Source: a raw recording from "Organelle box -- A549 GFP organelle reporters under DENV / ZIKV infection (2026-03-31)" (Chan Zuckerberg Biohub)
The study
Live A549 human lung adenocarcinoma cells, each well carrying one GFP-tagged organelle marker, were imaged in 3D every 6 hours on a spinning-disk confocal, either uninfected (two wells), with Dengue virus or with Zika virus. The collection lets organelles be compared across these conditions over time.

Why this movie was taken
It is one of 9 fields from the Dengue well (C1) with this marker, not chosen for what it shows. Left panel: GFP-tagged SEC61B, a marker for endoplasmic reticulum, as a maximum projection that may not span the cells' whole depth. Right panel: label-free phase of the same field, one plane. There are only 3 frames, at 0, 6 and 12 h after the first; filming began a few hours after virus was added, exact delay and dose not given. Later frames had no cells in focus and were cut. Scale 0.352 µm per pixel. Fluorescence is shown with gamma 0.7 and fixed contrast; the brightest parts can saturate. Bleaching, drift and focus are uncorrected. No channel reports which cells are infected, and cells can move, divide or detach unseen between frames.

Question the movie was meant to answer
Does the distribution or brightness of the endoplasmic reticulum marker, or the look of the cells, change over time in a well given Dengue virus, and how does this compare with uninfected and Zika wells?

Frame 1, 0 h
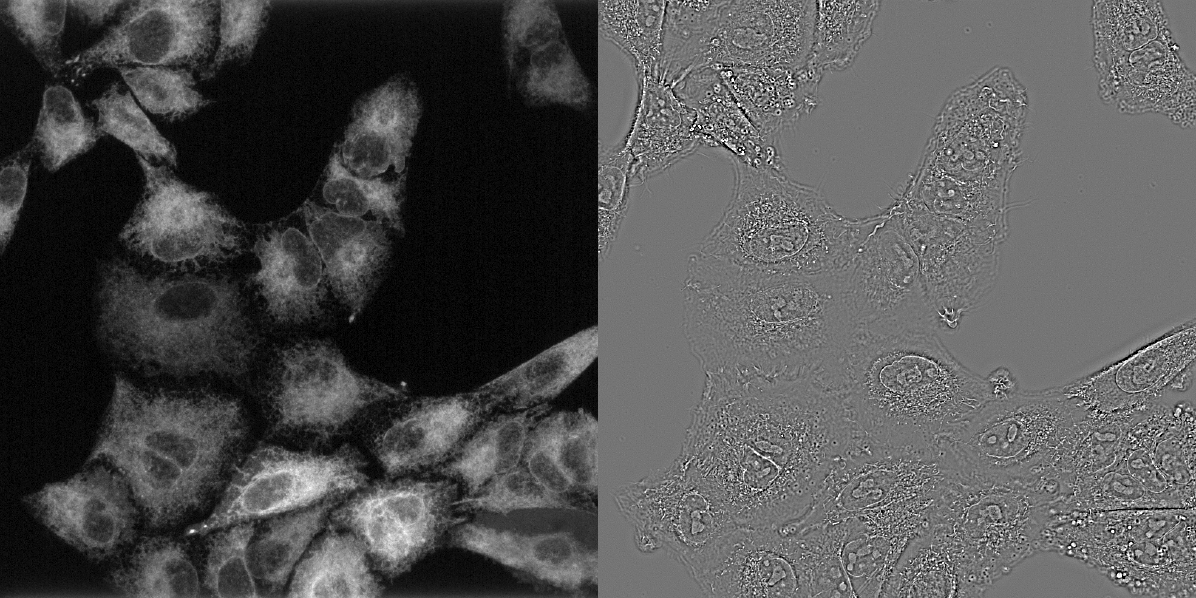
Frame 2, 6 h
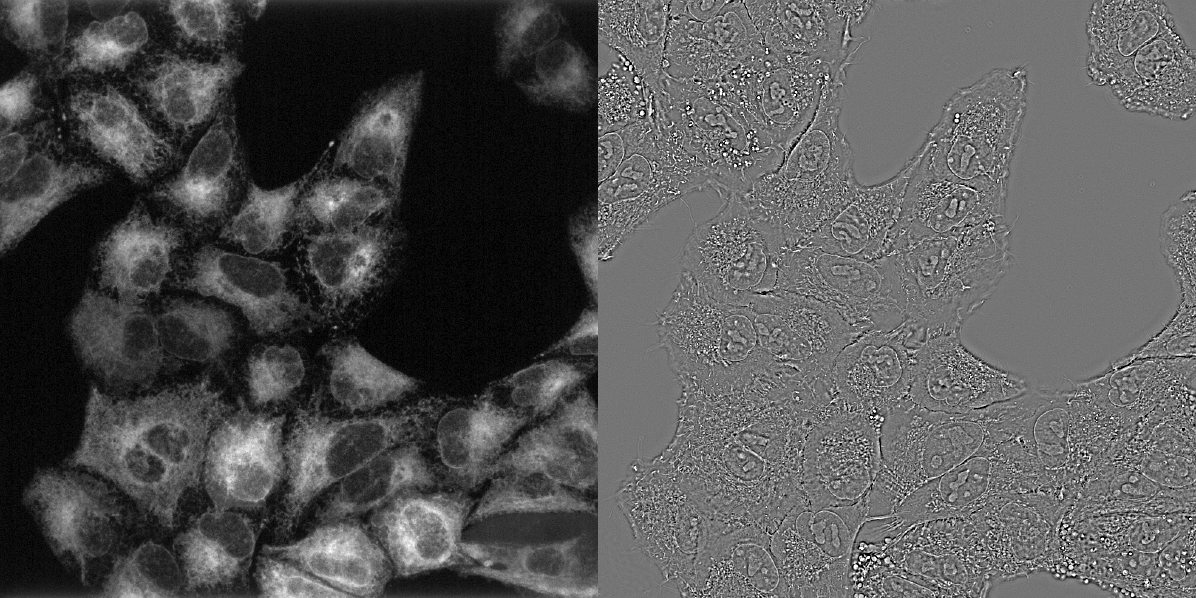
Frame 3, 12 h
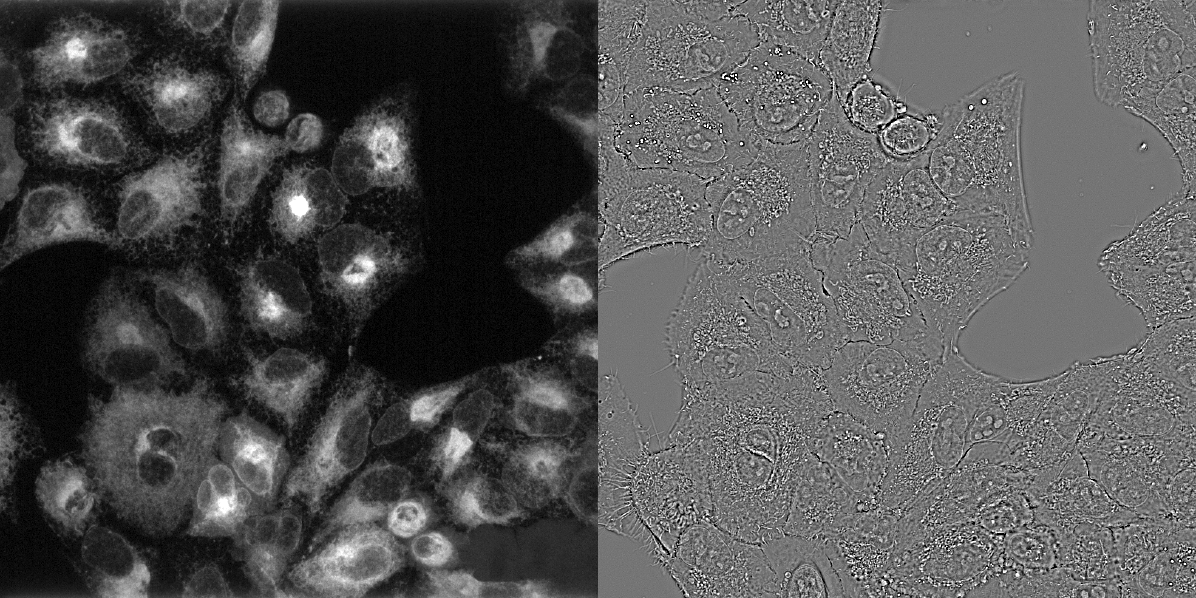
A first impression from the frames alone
One cell appears to build its ER mass around a pre-existing dark centre, which ends as an angular slit. Seen: what is probably the same cell has a faint rimmed dark spot at 0 h, a brighter ring at 6 h, and at 12 h a dense mass with a sharp-edged, elongated core free of marker. Inference: ER condenses around the Golgi or centrosome, and the core is squeezed or reshaped as the wall thickens. The core's contents are unknown; it could instead hold viral material or a vacuole. Identity across 6 h gaps is probable, not certain.

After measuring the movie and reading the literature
ER thickens around an existing dark spot
In one cell from a dengue-treated well, a dark spot was already there when the endoplasmic reticulum piled up around it over 12 hours, much like the ring-shaped viral compartments already described, but other cells showed the opposite order.

No marker in this movie shows infection, centrosome or Golgi, and frames are 6 h apart, so cause and core contents are untested. The one persistence test I could run came out at chance across the Dengue movies: 7 of 48 dark holes had another within 20 px 6 h later, against 13% for random bright points.

What is seen is one cell. A dark spot beside its nucleus is present in 3 of 3 frames. Its marker level stays flat (0.206, 0.223, 0.225) while the median wall rises from 0.33 to at least 0.57. At 0 h the spot is faint and uninfected cells have similar ones; the later dense wall is what differs. Identity across frames is probable from place, neighbours and nucleus.

The squeezing idea fails. The core measures 2.3 x 5.1, 3.3 x 5.3 and 2.3 x 5.6 um, so it was elongated from the start. The angular outline at 12 h is a visual impression, with one weak side.

The order is not general. Of four cored masses with a probable same-cell precursor, two had the hole first (this cell, clearly; its upper neighbour, probably, ending with several holes) and two in DENV_3 looked solid 6 h before they were cored. A cell between the first two ended solid, without a core.

The ER compaction itself is broader. Peaks over 2.2 times local background climb from 0-2 at 0 h to 11-24 in the last frames of all three Dengue and one Zika movies, and stay at 0-2 in two uninfected movies. There is one well per virus and fields are not independent.

A maximum projection tends to fill holes, not create them, but its depth may be partial, and ER above or below could set the flat core value. Saturation and downsizing limit the shape at 12 h.

The nearest known result is PMC8699624: Zika makes toroidal ER compartments with the centrosome in the core and Golgi at the core or surface, removal of the centrosome removes the hole, and DENV-2 forms similar toroids. PMC13288479 puts Zika and West Nile clusters at the microtubule organising centre in A549. A gap at the cell centre before compaction fits that model; phase shows no vacuole, in one plane.

What is left as new is one clear live case of hole first, wall later. Imaging every 10-15 min with centrosome, Golgi and dsRNA labels would test it.

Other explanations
1. An ordinary cell-centre gap at 0 h, unrelated to the later hole: about 20%. For: such spots occur in uninfected cells; pooled persistence is at chance. Against: same place beside the nucleus in 3 of 3 frames.
2. Different cells in the frames: about 10%. Against: neighbours and nucleus match.
3. Vacuole or droplet: about 8%. For: angular outline. Against: no rimmed body in phase there, but phase is one plane.
4. Core filled by viral material: about 7%. PMC8699624 puts dsRNA inside the ER mass close to the core.
5. Projection or display: about 8%. A maximum projection fills holes rather than making them within the included depth, but ER above or below the included planes could be missed, and ER over the hole could set the flat core value. Downsizing and saturation blur the angular edge.
6. Marker overexpression, or imaging stress: unlikely, since neither uninfected well has the rise. A well effect is not excluded.

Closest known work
NEAREST: PMC8699624 (opened). In SNB19 cells, Zika compacts ER into a juxtanuclear toroid (60% toroidal, 19% spherical at 24 h); centrosome in the core, Golgi at core and/or surface; without centrosomes all mature viroplasms are spherical; text citing Figure 1f,g says DENV-2 forms similar toroids (mature at 48 h). Same: dark-cored and solid ER masses, Dengue. Differs: other cell type, fixed time points for the ER series, no hole-first single-cell sequence in the passages read. LEFT AS NEW: only the order in a live cell, 1 clear case.
PMC13517270 (opened): Zika compartments form around the centrosome, needed for the hollow core; of MR-ZIKV, PR-ZIKV and YFV only MR-ZIKV consistently made toroids. Dengue not among them.
PMC13288479 (opened): in A549, West Nile and Zika replication vesicles and ER cluster at the MTOC. No Dengue or hole-first series in passages read.
PMC10754076 (opened): live Zika ER clusters converge into one perinuclear compartment, microtubule-independent; no hollow core in passages read.
PMC9640912 (opened): live Dengue, perinuclear ER signal rises over 20 h; no core in passages read.

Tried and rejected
First core segmentation leaked; replaced by an enclosed-basin sweep and line profiles. Eight-sector ring score gave over 100 hits in each listed frame, controls included; target scores 0.21, 0.21, 0.24 were unremarkable. The 'cored ER peak' counter missed the target because peaks sit on the wall, so its counts are not used. The looser hole filter (89 infected, 25 control hits) includes debris, rounded cells and nuclear lobes; the infected montage was capped at 60. Following its hits over 6 h gave chance-level persistence when Dengue movies are pooled. Phase correlation was inconsistent. No reliable frequency of cored masses was obtained. Of the cored masses in the back-tracing montage, those in DENV_7 and two in DENV_3 had no usable precursor (moved, or none clear), so they are not in the count of 4.

